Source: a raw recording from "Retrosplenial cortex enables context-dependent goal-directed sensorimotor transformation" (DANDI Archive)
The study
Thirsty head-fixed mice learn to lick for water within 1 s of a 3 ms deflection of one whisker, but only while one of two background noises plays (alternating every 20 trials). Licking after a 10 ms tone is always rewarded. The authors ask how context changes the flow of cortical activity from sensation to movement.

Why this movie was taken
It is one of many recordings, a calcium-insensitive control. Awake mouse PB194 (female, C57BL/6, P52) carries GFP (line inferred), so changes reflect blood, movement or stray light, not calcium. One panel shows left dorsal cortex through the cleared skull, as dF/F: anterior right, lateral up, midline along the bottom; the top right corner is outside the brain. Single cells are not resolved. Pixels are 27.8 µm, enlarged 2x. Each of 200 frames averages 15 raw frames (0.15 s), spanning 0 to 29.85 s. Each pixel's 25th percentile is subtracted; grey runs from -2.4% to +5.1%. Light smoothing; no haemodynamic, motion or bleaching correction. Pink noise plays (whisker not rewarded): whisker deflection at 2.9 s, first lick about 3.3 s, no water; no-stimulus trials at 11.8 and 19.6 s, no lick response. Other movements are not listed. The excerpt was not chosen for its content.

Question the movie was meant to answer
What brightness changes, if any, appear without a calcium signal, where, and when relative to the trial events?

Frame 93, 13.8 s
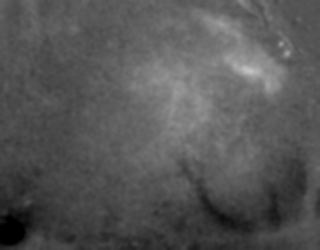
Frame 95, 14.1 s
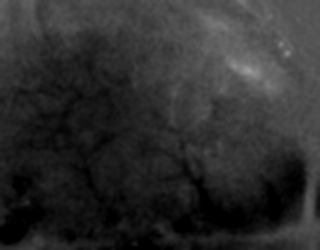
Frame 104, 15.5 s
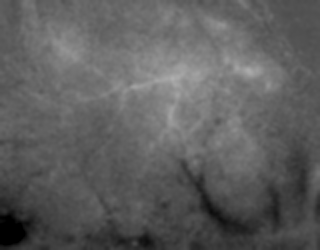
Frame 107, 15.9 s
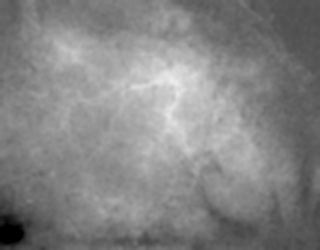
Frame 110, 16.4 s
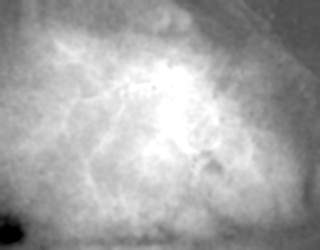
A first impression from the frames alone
Ordered four-stage blood-volume cycle that resembles a strain and release (Valsalva-like) manoeuvre. Seen: the posterior midline spot is dark from about 13.5 to 17.0 s. During that one dark period the cortex fills (peak near 14.4 s), then empties with bright central branches (15.9 to 16.5 s), then dims again. The spot flips from dark to bright between 17.0 and 17.2 s, just as the central tree turns dark. The notes treat these as successive separate movements or tone changes. Known: sustained straining raises venous pressure and then lowers arterial inflow, and release gives an arterial overshoot. Inference: one strain held for about 3.5 s could explain the whole order, including why midline veins stay full while the cortex empties, and why the arterial filling is too fast for ordinary tone. No breathing or body data are given, so independent events in sequence remain possible.

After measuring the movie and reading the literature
Brain blood-volume swing: real, but straining unproven
Once, in one mouse whose fluorescence does not report nerve activity, the cortex filled with blood, emptied and refilled in a different vessel pattern within about five seconds; whether the animal was straining could not be tested, and the full order did not recur.

What could not be tested comes first: no breathing, heartbeat, abdominal or video record was available, so every cause below is inference. A movement trigger was testable and failed. Only 3 of 23 edge movements in four GFP movies preceded an unusual cortical fall, about chance, and the main fall starts slightly before the edge shift.

What is seen is one event in one mouse. GFP does not report calcium, so the swing reflects blood, movement or light. Cortex dimmed to -1.8%, brightened to +3.5% and dimmed to -1.3% between about 13 and 18 s, while a patch outside the brain stayed flat. The two dimmings differ: their fine patterns correlate at 0.11 in pixels free of clipping, against 0.76-0.79 within each. The second outlines a central tree. Calling it arterial is inference.

The first reader proposed one held strain, timed by the dark posterior midline spot. The spot is dark for about 3.75 s, but its core is clipped. The claim that midline veins stay full fails: midline strip and anterior-medial vein empty with the cortex; only the spot core stays dark. Refilling begins slightly before the spot visibly brightens, though clipping could hide an earlier release.

A repeat check in the same mouse's other session partly favours that reader. Across both sessions, three of three long dark periods ended near a cortical filling with dark branches. Yet only one of three contained the whole order. In one the initial filling was absent; in another it came before the darkness. Filling led the flip by about 0.3 and 0.6 s, then lagged by 0.7 s, the last during a tone, lick and movement. Ten other dark-to-bright steps, mostly after short darkness, had no comparable tree filling. In PB193, paling and filling occurred with a bright midline.

Against my own reading, the main refilling is 1.5 times faster than any fall in the other three GFP movies, and the late filling in three of three periods suggests the spot may not be independent.

Nearest opened work reports early draining-vein decreases then arterial increases around locomotion; haemodynamic occlusion of GFP is known. The source paper, in passages read, shows only averaged controls. I judge a large vascular tone swing of unknown trigger most likely (about 45%), coincidence of ordinary events about 25%, and strain about 15%. Unclipped 100 Hz frames with respiration and body video would decide.

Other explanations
1. One held strain with release overshoot, about 15%.
For: in PB194, 3 of 3 spot-dark periods of about 2 s or more (one main, two in rec_16214255 at threshold 0) were accompanied or followed by cortical filling with dark branches: 17.55 s, 24.75 s (-1.53%), 29.55 s (-1.13%). In rec_16214255 the tree masks were chosen from those same dark frames, so their drops (to -0.33 and -0.44) are not independent.
Against: fill, emptying, refill within one dark period occurs in 1 of 3. In the 22.05-24.0 s period no initial fill occurs (early minimum -0.05%); in the 25.35-27.9 s period the cortex was already filled before darkness (-1.33%) and simply emptied. Timing is not locked: filling leads the flip by about 0.3 s in the main event, leads it by about 0.6 s at 24.15 s, and lags it by about 0.7 s at 28.1 s, where a tone, lick and edge movement confound it. The midline veins empty with the cortex. Ten other dark-to-bright steps, mostly after short darkness, gave tree changes of -0.08 to +0.29 against -0.68.

2. Coincidence of ordinary vasomotion and posture changes, about 25%.
For: swings of 1-3% recur in all movies; movement association is at chance.
Against: speed and size of the main swing.

3. Tissue displacement or stray light for the whole pattern, about 5%; not excluded for the spot.
For: spot correlates with anterior edge, r = 0.69.
Against: resolved trees, flat outside patch, edge at baseline from 14.4 s.

About 10% is left for causes not listed.

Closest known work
Nearest opened: PMC11931294 (passages; Eyre 2025). Locomotion in awake mice gives an early HbT drop in draining veins near the sagittal sinus, then a rise in arteries and parenchyma. Same: midline veins and cortex change in sequence. Differs: intrinsic imaging, locomotion averages, vein decrease first. Left as new: one unaveraged fill-empty-refill event with two vessel patterns, in one mouse.

PMC12119086 (opened, passages): haemodynamic occlusion changes GFP fluorescence in awake mouse cortex. Same source of contrast; differs in using averages and no multi-phase cycle.

PMC4181491 (abstract opening in search only): most dural vessels constrict during locomotion.
PMC4764666 (Gao & Drew 2016): not openable; known here through PMC11931294.
Garborg 2025 bioRxiv (abdomen-brain coupling): reference only in PMC11931294, not opened.
PMC7481125 (search text only): retrograde pial dilation in awake mice.

No mouse optical strain/release cycle appeared in searches at; the search covers only open titles and abstracts.

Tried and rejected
- Movement as trigger: 3 of 23 edge events, at chance. Dropped from the best explanation.
- "Fast filling is not special": withdrawn; the main fall is the fastest of four GFP movies.
- Clipping as cause of the two patterns: rejected, 0.11 in unclipped pixels.
- Earlier statement that the other session showed no central filling: corrected. A dark tree appears at frames 163-166, and again at 196-200 after tone and lick. The two tree masks overlap by only 26%.
- Midline-minus-adjacent trace: mirrors cortex (r = -0.78), not independent.
- Sustained edge displacement: absent from 14.4 to 17 s, with the lick as positive control; a strain without edge shift would be missed.
- Breathing and pulse: not attempted; 0.15 s averaging is too coarse.

Could processing make it? Subtracting a constant percentile per pixel cannot create a time course. The 15-frame averaging smooths onsets to 0.15 s and mixes movement with blood. Display clipping flattened the spot and parts of both fillings. The 30 s excerpt limits long dark periods to one in this clip. No motion correction was applied, so vessel outlines may include some displacement.

